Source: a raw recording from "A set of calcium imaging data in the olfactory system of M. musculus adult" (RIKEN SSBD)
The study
A collection of two-photon GCaMP recordings from olfactory sensory neurons and mitral/tufted cells in living adult mice, under controlled nasal airflow and odor presentation. Series vary airflow rate, odor, dilution, and periodic versus continuous airflow.

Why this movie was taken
It is one trial of many, in a tracheotomized mouse, with valeraldehyde 1:100 (name and dilution inferred from the file label). It shows olfactory bulb mitral/tufted cells expressing GCaMP3 (inferred to be dendrites in glomeruli). Exposure lasts 12 s; onset near 55 s is inferred from other trials, not recorded. Artificial sniffing is inferred at one cycle per 0.6 s. Both panels show the same 437 x 24 µm strip, 0.66 µm per pixel, enlarged 3x. Top: fluorescence (gray, fixed contrast, lightly smoothed). Bottom: dF/F against the 48-53 s mean, 4 µm blur: black no change, red +30%, yellow +80%, white +150% or more, blue -25%, cyan -50%. 263 frames, 0.106 s apart, each the mean of 3 scans, cover 48.0-75.8 s of an 81 s recording. No motion or bleaching correction; detector offset not subtracted; the fixed scale can clip.

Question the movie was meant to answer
Does fluorescence along this strip change around the odor exposure and, if so, where, when and with what relation to the sniff cycle?

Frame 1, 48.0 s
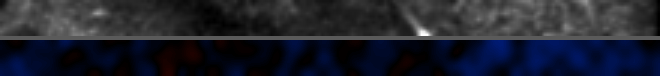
Mitral and tufted cells, the output neurons of the olfactory bulb, are at rest here, before the inferred odor onset. Each typically sends one apical dendrite into a single glomerulus, where its tuft receives glutamate from sensory axons that share one odorant receptor. Periglomerular and other interneurons shape that input, and spikes and synaptic currents let calcium into the dendrites, where GCaMP3 brightens with a lag of tenths of a second. Because the tracheotomy separates breathing from nasal flow, the experimenter sets the "sniff". Airflow alone can drive some sensory neurons mechanically, so glomeruli may follow the sniff rhythm even without odor. Valeraldehyde, an aldehyde, should then recruit only the glomeruli whose receptors bind it.

The resting GCaMP3 signal shows finely textured neuropil at both ends of the strip, probably dendritic tufts of separate glomeruli, with a dimmer stretch between them. One slanting process ends in a bright spot, perhaps a dendrite joining a thicker trunk or a soma cut by the strip's edge. Calcium signal is close to the baseline mean over most of the strip, but modestly below it in the neuropil beyond that process. This could be the trough of a sniff-locked rhythm or slow spontaneous drift; one frame cannot separate them.

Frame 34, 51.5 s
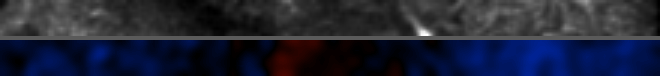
The bulb output neurons are still in their pre-odor state, but their dendrites already keep a steady beat. Beyond the slanting process, calcium in the neuropil swings about 8% above and below its mean through six cycles, cresting near 48.2, 48.8, 49.4, 50.0, 50.6 and 51.2 s, a period of 0.60 s. That is the inferred sniff cycle, so airflow is probably exciting mechanosensitive sensory axons, which release glutamate onto the tufts at each sniff; in other mice, airflow entrains sensory neurons and bulb output neurons without odor [PMC7378796]. Slow drift cannot explain it.

The near-end neuropil beats at the same period with about half the size, roughly 5%, and crests slightly earlier, by less than one frame on average. Glomeruli that differ in mechanosensitivity or in their mix of mitral and tufted cells could show such an offset. The dim middle stretch nearest the slanting process has no such beat; its calcium only drifts, about 5% up near 49 s and 3% down by 50.3 s. A movement shared by the strip should have modulated it too, so the rhythm is probably real dendritic calcium.

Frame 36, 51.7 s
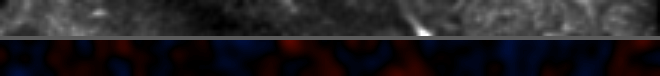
The dendritic tufts beyond the slanting process are rising on one stroke of their rhythm, driven by a brief shared excitation. Their calcium is about 10% below the baseline mean at 51.5-51.6 s and reaches about that mean by 51.7 s, the farthest part slightly above it. The jump takes about 0.1 s and spans nearly the whole neuropil, as expected if common sensory axon input depolarizes many dendrites together at each sniff.

The near-end neuropil recovers from a shallower dip one frame earlier, by 51.6 s, in keeping with its lead in earlier cycles. In other mice, tufted and mitral cells lock to different phases of the sniff even without odor [PMC7378796], so the stagger may reflect cell type as well as the timing of each glomerulus's sensory input. Small tissue movement is an unlikely cause, since it should not make one region lead the other cycle after cycle. The raised middle patch breaks into flecks no larger than frame-to-frame noise and carries no sign of the beat.

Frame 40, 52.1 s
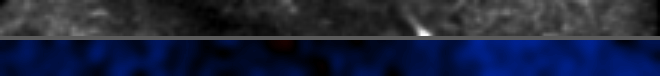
The dendritic tufts have completed another small calcium rise and are falling into a trough, still before the inferred odor onset. Beyond the slanting process, calcium peaks about 5% above its mean at 51.8 s, returns to it by 51.9 s and drops to about 11% below by 52.1 s, one more cycle of the 0.6 s rhythm. Excitation from airflow-sensitive sensory axons has probably lapsed, letting pumps and buffers clear dendritic calcium.

The near-end neuropil again changes first: it crests at 51.7-51.8 s, is already dipping by 51.9 s and bottoms near 6-7% below at 52.0-52.1 s. The stagger between regions therefore persists on the falling phase, as expected if each is driven at its own sniff phase. The dim middle stretch falls only about 3%. The loss is quick for GCaMP3, so some contribution from the mouse's own tracheal breathing is conceivable, but breathing would have to match the sniff period and spare the middle.

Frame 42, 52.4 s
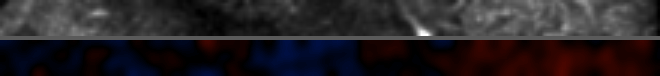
The dendritic tufts beyond the slanting process have received another shared excitation, still before the inferred odor onset. Their calcium signal begins to recover by 52.2 s, then crosses to about 5% above its baseline mean by 52.4 s, with most of the rise in the last 0.1 s. The previous upstroke was at 51.6-51.7 s, so the 0.6 s interval of the earlier cycles is kept. Such regularity fits an externally paced, airflow-driven rhythm, probably mechanosensitive sensory axons releasing glutamate onto these dendrites with each sniff. Without a flow record, the link to the sniff is still inferred.

The near-end neuropil again recovers earlier, nearing its mean by 52.2 s, but then stays mottled around it, so its drive appears weaker. Part of the dim middle stretch stays slightly below its mean as the far tufts rise. That regional difference, with the slanting process holding its place, argues against a uniform focus shift, though the mouse's own tracheal breathing could still contribute a little.

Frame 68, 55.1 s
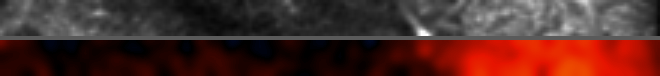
The dendritic tufts beyond the slanting process have begun a strong, shared calcium rise, the first change to stand clearly above the small rhythm. Their signal is near baseline at 54.7 s, crests about 12% up at 54.8 s, and jumps from about 7% to roughly a third above baseline between 55.0 and 55.1 s, with dendrites brightening in place, so movement is a poor explanation. The timing fits the inferred odor onset. Probably, sensory axons whose receptors bind valeraldehyde are releasing glutamate onto these tufts, and local excitation among the dendrites may amplify it. An airflow or valve transient at odor switching could also contribute.

The response is regional: it fades around the slanting process, while the middle stretch and near-end neuropil stay close to baseline, as expected if their glomeruli receive little input from these receptors so far.

Beforehand, the far tufts kept their 0.6 s rhythm, dipping near 52.8, 53.4, 53.9 and 54.6 s. That rhythm would put 55.1 s near a trough, so the rise is added drive.

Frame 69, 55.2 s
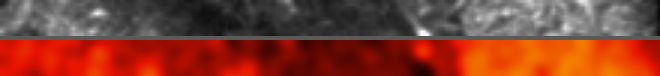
The near-end dendrites have now joined the response, about one frame (0.1 s) after the far tufts. Their calcium jumps from baseline to roughly 25-35% above it, with the same fine processes brightening in place, while the far tufts climb further, to about 45-55%. This corrects my suggestion that the near-end glomeruli receive little odor-driven input: they were only later.

The middle stretch rises less, perhaps 10-20%, so excitation did not simply spread along the strip from the far end. More likely, separate sets of sensory axons drive each region, and receptors with weaker affinity for valeraldehyde, or cells under stronger inhibition, reach threshold later. The middle rise may be partly out-of-focus light from active neuropil.

In the pre-odor rhythm the near end changed first, so its lag here suggests odor drive sets its own timing. An airflow transient at odor switching could still recruit both regions. The bright spot at the base of the slanting process barely changes, about 6%, so that cell shows no clear odor response. A separate fine process beside it, previously dim, rises by about 30% and is probably a dendrite of another, activated cell.

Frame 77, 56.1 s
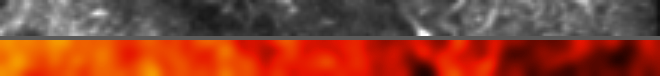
The far neuropil has split into two differently driven groups, so I was wrong to treat it as one unit. Most of it holds near 50% above baseline until 55.4 s, eases to about 40% by 55.7 s, then falls to roughly 15% by 56.1 s. Excitation there has probably ended, through sensory adaptation or inhibition from periglomerular and other interneurons, although the sniff trough could add to it. Beside the slanting process, a curved dendrite and its surroundings hold a later plateau, with the dendrite near 65-75% at 55.4-55.7 s, and are still about 30% up. That sharp boundary suggests a glomerular border or an individual cell's trunk.

The near-end dendrites peak near 45% at 55.3-55.4 s, dip to about 25% at 55.6 s, and rebound to 50-60% by 56.0 s, as expected if each sniff delivers a new pulse of odor-driven input. The middle stretch follows about 0.1 s behind the near end, reaching 30% by 55.4 s, but then stays at 25-30% without a comparable second pulse. Opposite changes at the two ends argue against a uniform focus shift.

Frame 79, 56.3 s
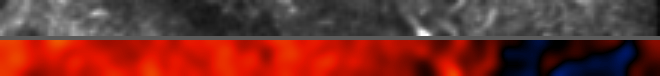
The output-neuron dendrites at both ends are now losing calcium together, as expected when sensory input lapses between sniffs. The near-end tufts fall from roughly 50-60% above baseline to about 30% within 0.3 s, so their rebound was a second brief pulse, about 0.6 s after the first, which matches the sniff period.

The tufts beyond the curved dendrite drop from about 15% up to their mean or slightly below, without having shared that second pulse. Probably adaptation or interneuron inhibition has curtailed their drive. Active suppression is not required, because they dipped about 10% below the mean before odor, and that rhythm predicts a trough around now. The curved dendrite's group, still about 15-20% up, keeps its sharp border, which supports separate drive.

The middle stretch nearest the slanting process holds near 25-30% while the near end loses almost half its signal. This weakens my out-of-focus explanation and suggests slower, sustained local activity.

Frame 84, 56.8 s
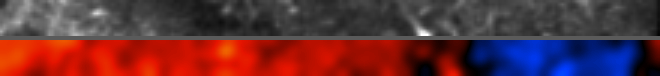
The near-end tufts have fired a third odor-driven pulse, while the far tufts sink into suppression. Near-end calcium climbs from about 30% above baseline to roughly 45-70% by 56.5 s, then falls back near 30% by 56.8 s. Peaks near 55.3, 56.0 and 56.5 s fit a 0.6 s sniff, each probably delivering fresh sensory input.

The pulse extends through the adjoining dim stretch and stops at a sharp edge, beyond which tissue eases slowly from about 30% to 20%. The middle stretch therefore contains at least two groups, and only the one toward the slanting process is sustained.

The far tufts fall steadily to roughly 15% or more below their mean, deeper than their pre-odor troughs and without the upstroke their earlier rhythm predicted. Interneurons may be silencing their resting activity, but loss of sensory glutamate is at least as likely: in other mice, suppression of mitral and tufted calcium was nearly always accompanied by suppressed glutamate input [PMC8059884]. The curved dendrite's group also drops to baseline or slightly below, while a neighboring process stays about 25% up, so a uniform focus shift is unlikely.

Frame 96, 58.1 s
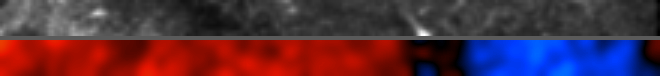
The near-end tufts keep following the sniff, while the far tufts settle into sustained suppression. Near-end calcium crests at about 40-60% above baseline at 57.1 s and 40-50% at 57.7 s, with troughs near 56.9, 57.4 and 58.1 s. That spacing matches the 0.6 s cycle, so sensory axons probably deliver a fresh burst of glutamate each sniff. Both crests and troughs are sinking, the last trough to 20-25%, perhaps early adaptation.

The large pulses still stop at the sharp edge within the middle stretch. Beyond it, calcium stays near 20-25% with only a ripple of a few percent, cresting slightly ahead of the near end, which supports slower, sustained drive to a separate group.

The far tufts sink to about 25% below their mean, and their rhythm shrinks from about 8% either way to about 1%. Tissue movement would still modulate this visible neuropil, so the lost beat was real calcium, now blocked together with resting activity. The curved dendrite's group, the later responder, joins them at roughly 15% below, and the neighboring process fades almost to baseline. Interneuron inhibition or weakened sensory release could do this; bleaching would not spare the near end.

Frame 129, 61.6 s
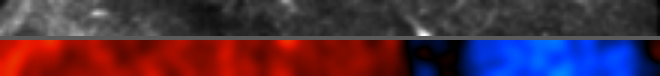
The output neurons are now in a steady state: sniff-paced excitation on one side of the slanting process and sustained suppression beyond it. The near-end tufts fire six more pulses, near 58.3, 58.9, 59.5, 60.1, 60.7 and 61.3 s, each probably a new burst of glutamate from sensory axons. The outermost dendrites crest at about 45-55% above baseline and their neighbors at 35-40%, and both fall back to about 15-25% between sniffs, so calcium does not clear fully before the next burst. Neither crest nor floor changes much over these three seconds, so the early decline has slowed and any adaptation is now slight.

The pulses shrink abruptly at the sharp edge. The group toward the slanting process keeps only its small ripple, about 3% either way and roughly 0.1 s ahead of the near end, on a level of 15-25%. Sensory input therefore reaches it each sniff too, but slow decay or sustained drive smooths it.

The far tufts hold about 25% below their mean and the curved dendrite's group about 15%, almost without rhythm. A plateau suggests that resting activity is nearly silenced, or that inhibition has reached a constant level; bleaching would have kept lowering the signal.

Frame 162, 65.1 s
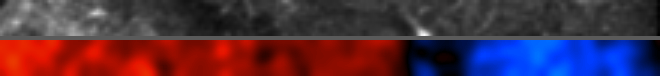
The output neurons hold the same split state, roughly 10 s after the inferred onset, and the near-end tufts still answer every sniff. Pulses crest near 61.9, 62.5, 63.1, 63.7, 64.3 and 64.9 s, so sensory axons are probably still releasing glutamate at each 0.6 s cycle. The outermost dendrites keep crests of about 43-49% above baseline, while their neighbors slip from about 40% to 30% and the adjoining dim stretch from about 33% to 27%. Floors also sink, to roughly 12-19%. A local decline with the outermost group nearly spared suggests adaptation that differs between cells or glomeruli, with the outermost receiving the strongest drive.

The pulses still drop sharply at the edge within the middle stretch; the sustained group beyond it eases from about 20% to 15%, keeping its small, earlier ripple, consistent with slow adaptation under continuing input.

The far tufts remain about 25% below their mean and the curved dendrite's group 15-20% below, with almost no rhythm and no recovery, so suppression persists with the presumed odor.

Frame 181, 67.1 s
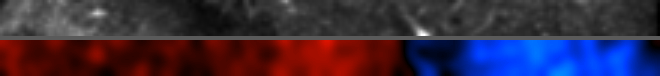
The near-end tufts are still driven sniff by sniff, but the response is weakening. The outermost dendrites crest at about 44% above baseline at 65.5 s, 40% at 66.1 s and 38% at 66.7 s, their neighbors at about 33%, each burst probably a new release of glutamate from sensory axons. The floor between pulses has sunk to about 10-20% at 66.5 s and about 10% throughout by 67.1 s, so calcium now clears further before the next sniff. Sensory adaptation is likely; the presumed end of odor near 67 s could contribute only to the last low.

At those two lows the group toward the slanting process stays near 17%, level with or above much of the near end. It follows the sniff weakly, cresting near 65.9, 66.6 and 67.0 s, on average about 0.1 s ahead of the near-end pulses. An earlier phase means it is not simply picking up scattered light from them, and supports its own sensory input. The far tufts remain about 25% below their mean, so suppression has not yet lifted.

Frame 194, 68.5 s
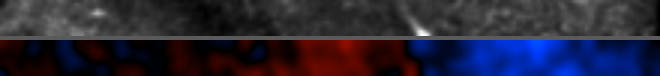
The odor-driven excitation ends in the near-end tufts, and about a second later suppression of the far tufts begins to lift. Near-end calcium makes one last, smaller pulse, about 15% above baseline at 67.2-67.3 s, then falls to its mean by 67.7 s. It still beats faintly, up about 4% at 67.9 s, down 6% at 68.3 s and back to its mean at 68.5 s, much like the weak pre-odor rhythm. Sensory axons have probably lost their valeraldehyde drive, which fits odor ending 12 s after the onset response.

The far tufts do not recover with that loss; they sink slightly further, to nearly 30% below their mean at 68.2 s. Fast lateral inhibition from the near-end tufts is therefore a poor explanation for their suppression. They then rise within 0.2 s to about 15% below, most strongly at the farthest part, with fine dendrites brightening in place. So abrupt a step suggests a sniff-driven input breaking through.

The group toward the slanting process falls from about 17% to 6% by 67.6 s and then holds near 5-10%, so its drive lapses at almost the same time. One small spot within it stays 15-25% up from 67.7 to 68.5 s, perhaps a single dendrite still active.

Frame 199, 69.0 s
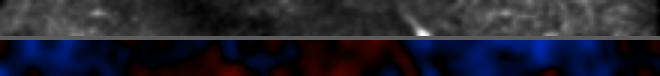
The far tufts are regaining their sniff-linked rhythm as suppression loosens. Their calcium slips from about 15% below the mean to 20% below by 68.8-68.9 s, then jumps within 0.1 s to roughly 7% below, with the farthest part reaching its mean and fine dendrites brightening in place. This upstroke follows the previous one by about 0.6 s, which supports my reading of that step as sniff-driven input. Sensory axons are probably exciting these dendrites again while whatever held them down wanes, though the mean is only regained at the farthest edge.

The near-end tufts sink from their mean to about 5-7% below by 68.8-68.9 s and recover only partly, to about 3-6% below, while the adjoining dim stretch reaches its mean. They keep a shallow beat around a slightly lowered level, so adaptation or lingering inhibition may be holding them there; their low as the far tufts rise also argues against a uniform focus shift.

The group toward the slanting process eases from about 9% to 3%, as expected if its sustained drive is running down.

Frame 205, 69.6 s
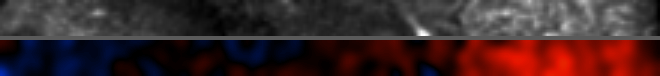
The far tufts have moved from suppression to rebound, with each sniff now driving larger swings than before the odor. Their calcium jumps from about 7% below the mean at 69.0 s to about 10-13% above at 69.1-69.2 s, sinks to about the mean or slightly below by 69.4 s, then leaps within 0.1 s to 20-30% above at 69.6 s. Upstrokes about 0.6 s apart, each reaching higher, fit sniff-timed sensory input onto recovering dendrites.

The first crest only matches the pre-odor peaks, but the second exceeds them, so waning inhibition alone is incomplete; rebound excitability or residual, diluted valeraldehyde could add drive. These tufts also responded first at onset, so their receptors may be the most sensitive. In other mice, the more sensitive glomeruli are the ones whose output falls again as odor concentration rises, an effect attributed to inhibition [PMC11908152]. Depolarization block of the sensory neurons would look similar. Either way, odor clearing through lower concentrations would excite them again.

The rebound stops sharply short of the slanting process. Near-end tufts stay about 3-8% low, and the formerly sustained group is within a few percent of its mean, which argues against a shared focus shift.

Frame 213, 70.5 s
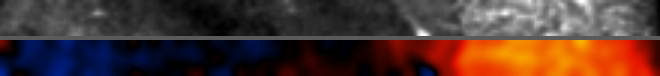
The far tufts' rebound has grown into an off-response as strong as, or slightly stronger than, their response at odor onset, about 3 s after the presumed odor end. Their calcium peaks near 40% above the mean at 69.8 s, falls to about 15% by 70.1 s, then leaps from about 25% to 50-70% between 70.2 and 70.4 s. The peaks are 0.6 s apart with a higher trough between them, so each sniff probably adds excitation before calcium has cleared.

Such growth goes well beyond simple loss of inhibition. It favors residual valeraldehyde diluting into a range where highly sensitive receptors drive these tufts best, after a higher dose had shut them down through depolarization block of the sensory axons or strong glomerular inhibition. Post-inhibitory rebound remains possible.

The strip between these tufts and the slanting process now rises to about 20%, perhaps partly as scattered light. The near-end tufts stay about 2-8% low, dipping slightly with the far trough, so a small shared sniff component is present but cannot explain the large pulse.

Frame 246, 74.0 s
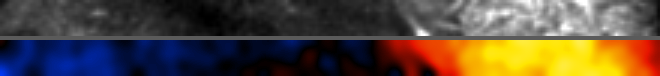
The far tufts' off-response has grown into a strong sniff-by-sniff rhythm, now larger than anything they showed during the presumed odor. Their calcium crests at about 68% above the mean at 70.9 s, 78% at 71.6 s and roughly 80% at each following sniff through 74.0 s, and falls back to about 40-45% in between. The floor rises over the first few pulses, from about 30%, and then holds, as expected if each burst of sensory glutamate arrives before calcium has cleared. Drive lasting seconds and paced by the sniff weakens post-inhibitory rebound, typically a briefer event, and favors continued release from sensitive sensory axons, probably because residual valeraldehyde has diluted below the level that shut these tufts down.

The strip beside the slanting process crests higher each sniff, from about 25% to 37%, perhaps by joining the response, though scattered light could contribute. The process's bright spot stays within about 5% of its mean, as it did at odor onset, so its cell seems uninvolved in either response.

The near-end tufts sit 5-13% low, and the formerly sustained group drifts to its mean. Lateral inhibition from the active far tufts may help, but the near-end low preceded their surge.

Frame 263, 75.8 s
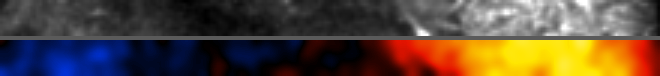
The far tufts keep firing a full pulse with every sniff. Their calcium alternates between about 80% above the mean at 74.0, 74.6, 75.2 and 75.8 s and about 40% in between, with the farthest edge falling nearly to its mean at 74.3 s. Sensory axons probably release glutamate each sniff, and calcium clears only partly before the next burst. Equal crests nearly 9 s after the presumed odor end favor persistent sensory drive, perhaps from residual valeraldehyde, over brief rebound.

The strip beside the slanting process pulses weakly in step, between about 20 and 37%, still possibly as scattered light. The near-end tufts stay about 8-13% low and, like the dim stretch beside them up to the sharp edge, carry a faint beat of about 2% either way. It leads the far pulses by slightly less than one frame, as the near end did before odor, so it is probably the same airflow-driven rhythm at about half its earlier size. A near end that rises and falls almost together with the far tufts argues against lateral inhibition timed to each far pulse; slower inhibition or adaptation could explain the lowered level.

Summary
Mitral/tufted dendrites collect glutamate from sensory axons in glomeruli, where interneurons shape their output; GCaMP3 reports the resulting calcium with some lag. Before the presumed odor (48-55 s), the far tufts beat every 0.60 s, about 8% above and below their mean, and the near-end tufts beat at half that size slightly earlier, probably driven by airflow. At 55.1 s the far tufts rose to about a third above baseline, and the near-end tufts followed one frame later. By 56.8 s the regions had diverged. Near-end tufts pulsed with every sniff, cresting at 45-70% early and about 35% late, until about 67.3 s. The group toward the slanting process held a slowly declining 15-30% with only a small ripple. The far tufts fell about 25% below baseline, lost nearly all their rhythm, and stayed there until about 68.3 s. They then recovered in 0.6 s steps, passed baseline at 69.1 s, and from about 71.6 s pulsed between 40% and 80% at each sniff to the movie's end, while near-end tufts sat about 10% low. A dose too high for a very sensitive glomerulus, acting through depolarization block of its sensory axons or through glomerular inhibition, followed by dilution, could explain the far tufts; the movie does not choose between them.

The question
Yes, fluorescence changes, and the movie shows where, when and with what period. The 55.1 s frame shows onset in the far tufts; 58.1 s shows near-end excitation beside far suppression; 68.5 s shows the near end back near baseline and suppression starting to lift; 75.8 s shows the large late response. Opposite changes along one strip rule out bleaching or a uniform focus shift as the main cause. The same 0.60 s period runs before odor, through near-end excitation and through the far off-response, matching the inferred sniff. The far rhythm almost vanishes during suppression and no matching sideways movement accompanies it, so it is mainly calcium. Apart from the onset, the near end leads the far tufts by slightly less than one frame, and the sustained group's ripple leads the near end by about 0.1 s. Without flow or odor records, the absolute sniff phase, odor timing and odor specificity remain unproven; breathing may add a small component.

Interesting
1. The far tufts respond more strongly after the presumed odor than during it. Sensory neurons leaving depolarization block, release from dose-dependent inhibition, or post-inhibitory rebound could do this. Suppressed mitral/tufted calcium usually accompanies reduced glutamate input [PMC8059884], but sensitive glomeruli can also be inhibited at high dose [PMC11908152]. The pattern is clear in this trial, the cause uncertain. Test with a dilution series while imaging sensory axon terminals: block predicts that axon calcium also falls and later surges; inhibition acting on the output neurons predicts that it stays high during suppression.

2. A sharp edge within the dim middle stretch separates pulsing tufts from a group with sustained calcium and a small, earlier ripple. They may be different glomeruli, or tufted and mitral cells with different dynamics. I am fairly sure of the edge, unsure of identity. Test with single-cell labeling and varied sniff rates.

3. The curved dendrite's group peaked later (55.4-55.7 s) than neighboring far tufts, then joined their suppression. It may be one cell or glomerulus with weaker drive or slower inhibition. Confidence is moderate, from one onset. Test with repeated trials, dendrite tracing and local GABA receptor block.

